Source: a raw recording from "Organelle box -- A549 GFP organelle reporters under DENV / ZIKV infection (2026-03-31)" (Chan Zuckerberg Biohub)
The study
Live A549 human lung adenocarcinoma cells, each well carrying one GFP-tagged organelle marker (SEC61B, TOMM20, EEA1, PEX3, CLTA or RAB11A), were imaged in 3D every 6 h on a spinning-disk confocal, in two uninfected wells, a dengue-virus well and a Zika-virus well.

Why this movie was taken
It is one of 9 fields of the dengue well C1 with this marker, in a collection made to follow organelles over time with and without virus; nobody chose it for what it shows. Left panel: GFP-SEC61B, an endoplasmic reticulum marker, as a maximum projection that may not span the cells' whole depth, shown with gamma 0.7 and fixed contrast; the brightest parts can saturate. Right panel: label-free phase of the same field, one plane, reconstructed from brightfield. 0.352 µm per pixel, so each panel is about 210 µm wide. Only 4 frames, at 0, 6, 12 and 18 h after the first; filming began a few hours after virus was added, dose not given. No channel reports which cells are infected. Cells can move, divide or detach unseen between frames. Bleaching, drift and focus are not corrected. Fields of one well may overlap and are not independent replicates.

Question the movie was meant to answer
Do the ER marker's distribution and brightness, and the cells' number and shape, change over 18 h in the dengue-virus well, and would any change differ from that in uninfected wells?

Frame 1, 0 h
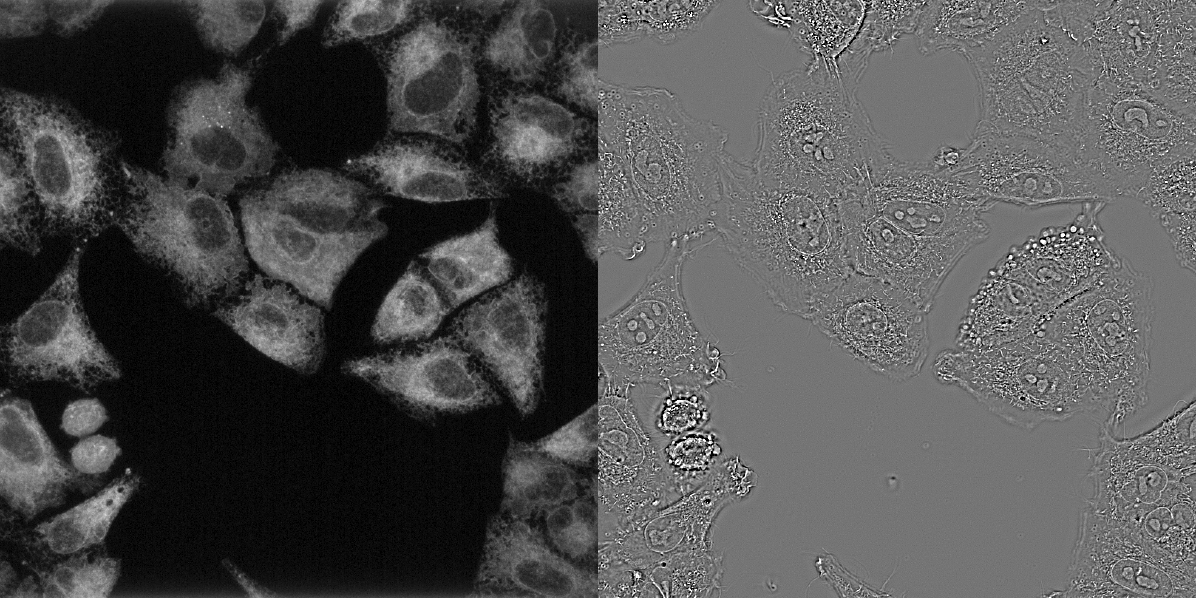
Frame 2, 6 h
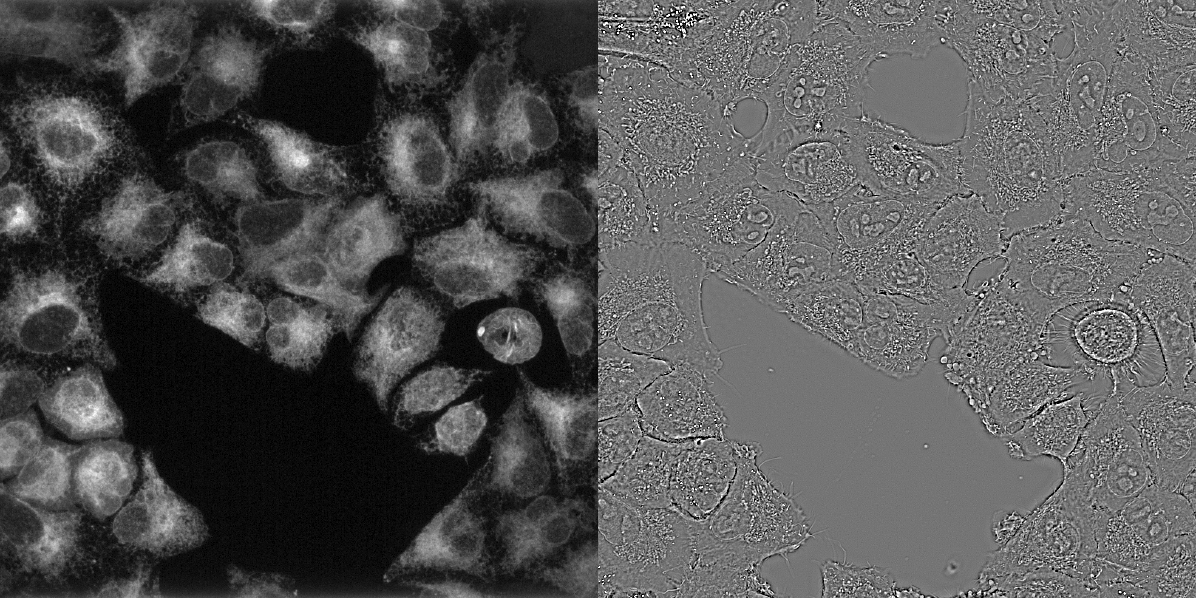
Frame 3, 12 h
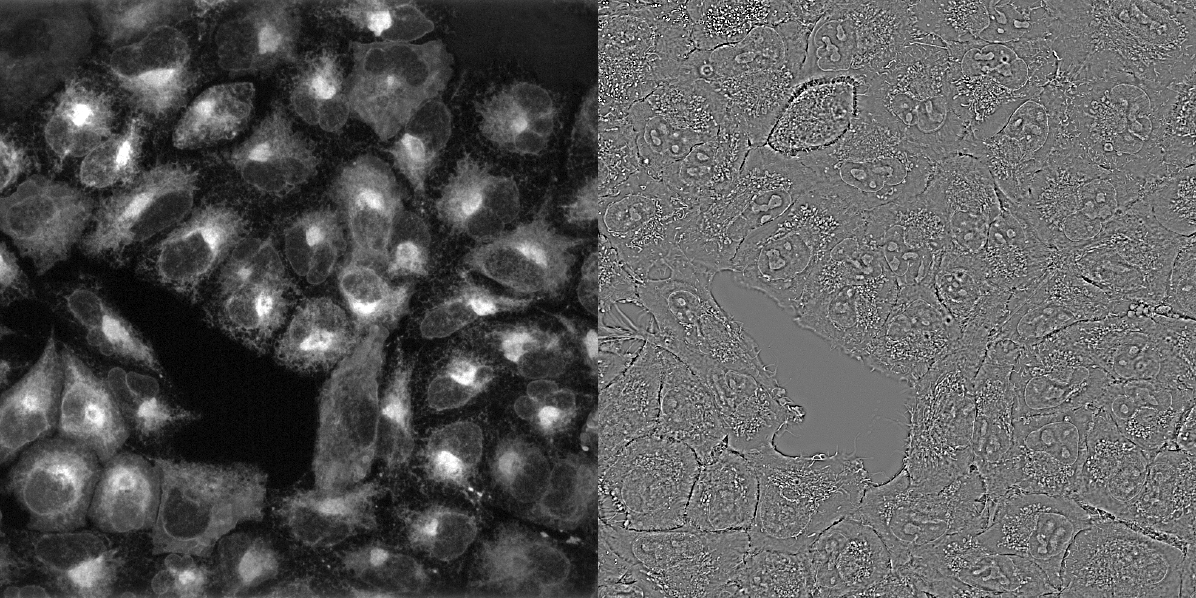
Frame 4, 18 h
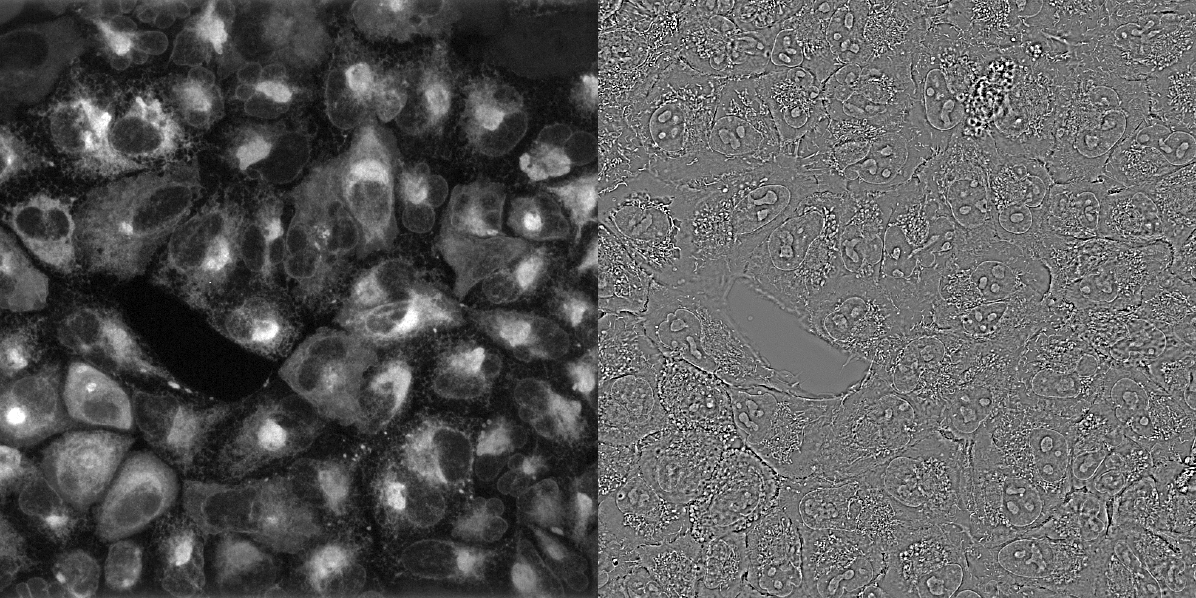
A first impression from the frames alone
Compact neighbours lose or lack the mass and become vesicle-filled together by 18 h. Seen: compact bright cells occupy this place at 6 h, show juxtanuclear masses at 12 h, and at 18 h three have smooth diffuse ER, one with only a small bright spot, while phase shows cytoplasm crowded with refractile droplets or vesicles. The change is shared by adjacent cells. Inference: they may be a clone, perhaps from the rounded pair nearby at 0 h, that inherited a common state, or neighbours at a synchronised late stage in which the mass disperses. Replacement by other cells is also possible.

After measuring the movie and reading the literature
Bright ER masses dim in some neighbouring cells
In one dengue-virus field, 3 of 4 touching compact cells, matched by eye across a 6 h gap, had a much dimmer or smaller bright clump of endoplasmic reticulum at 18 h than at 12 h and looked somewhat more granular, but 2 of 3 ordinary cells nearby dimmed too, so the change is not special to that group and its cause is untested.

What cannot be tested comes first: no channel shows infection, no frames lie between 12 and 18 h, lineage is not marked, and the chance level of neighbours changing together was not measured. Cause, clone and stage stay open.

Seen: four compact cells (A-D) at 12 h are matched by arrangement to four at 18 h. In 3 of 4 the bright juxtanuclear ER mass is smaller or dimmer: 58 to 16, 46 to 7 and 49 to 6 um2 above a fixed level, while A rises from 34 to 48. The result holds with enlarged outlines, but at a lower level C falls only from 78 to 66, so it dims and spreads more than it disappears; C keeps a ring and D a crescent.

The group is not special. Of three matched nearby cells, two dim as strongly (36 to 3, 21 to 0 um2) and one does not (42 to 47). Mass area falls in 3 of 3 dengue-well fields between 12 and 18 h but rises in the Zika field, and most dengue-well masses remain (34 to 27, 19 to 20, 21 to 19).

Phase granularity rises in B, C and D, about 1.4 to 1.7 fold once scaled to the frame's contrast, with no rise in A or the field. Large vesicles are not in excess, and one uninfected field reaches the same spot density at 0 h. 'Vesicle-filled' is too strong; the granules are unidentified.

The closest repeat is one touching pair in DENV_6 (80 to 6 and 23 to 3 um2), one visibly losing its reticular network. No traced loss was found in DENV_4, the Zika field or two uninfected fields; the uninfected fields have few masses to lose, and they do contain diffuse flat cells, so diffuse GFP does not mark infection.

Could the data form produce it? Bleaching and display scaling, no: mean foreground is constant and A brightens. The maximum projection could: it may miss part of tall cells, and the two dimmed neighbours look blurred. The single phase plane could contribute to granularity. Replacement during 6 h is also possible.

Preferred reading, inferred and at about 45%: single cells disperse or shrink the mass after it forms. A clone is unsupported, since A behaves oppositely.

Formation of such a mass, often ring-shaped, is known in Zika and dengue infection (PMC8699624, PMC10754076, opened in passages). Only its later dimming was not found in the passages read, and it rests on few cells here. Filming every few minutes through the full depth, with viral protein and lipid-droplet markers, would decide.

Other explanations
1. Local focus, cell height or projection depth, about 30%: the projection may miss part of tall cells, and two nearby dimmed masses look blurred. A phase-plane shift could also raise granularity. Against: A and B keep sharp bright bodies in the same region and frame; the DENV_6 pair is flat.
2. Replacement or mis-tracking, about 15%: against it, the neighbour arrangement is kept. Not excluded.
3. Pre-existing compact granular cell type unrelated to infection, about 10% for the phase part: droplet-rimmed compact cells exist at 0 h here and in DENV_6, and an uninfected field reaches the same spot density at 0 h. Against: B, C and D were at field level at 12 h.
4. Clone or inherited state, under 10%: no lineage data; A behaves oppositely, and unrelated-looking neighbours also dim.
5. Bleaching or display scaling: rejected; mean foreground flat (0.212, 0.218, 0.216, 0.211), saturation at most 0.2%.

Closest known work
Nearest opened: PMC8699624 (passages). ER condenses into one juxtanuclear, mostly toroidal compartment, mature in 23% of ZIKV-infected cells at 12 h and 79% at 24 h; DENV slower (48 h). Same: juxtanuclear ER mass, ring shape. Differs: SNB19 cells; loss not described in the passages read.
PMC10754076 (opened, passages): live ZIKV-infected HeLa with an ER marker; small clusters disappear as the perinuclear main compartment forms, followed to about 28-32 h; DENV similar. Differs: the main compartment grows in the passages read.
PMC9640912 (opened, passages): live DENV protease reporter with ER marker, 20-24 h; no mass dispersal in the passages read.
PMC7708840 (abstract only): dense central ER tubular matrices in ZIKV infection.
PMC7662613, PMC2760139 (abstracts only): lipid droplets in DENV infection; relevant only if the granules are droplets.
PMC2668765 (abstract only): ER fragmentation in neurons.
Left as possibly new: only the later dimming or loss of the mass, in few cells.

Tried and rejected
Relative mass threshold (1.8x cell median) kept a 'mass' in D through its crescent; fixed levels were used and varied. Larger-body detector did not separate the group though it responded to visible droplet-rimmed cells at 0 h, so crowding by large vesicles is not supported. Texture loss in the group is small and confounded by thickness. The unscaled spot rise is partly a field-wide rise in phase contrast. The idea that dimming is special to the compact group was rejected: 2 of 3 nearby cells dim too. A sixth movie could not be opened. Chance level of adjacent losses not measured.

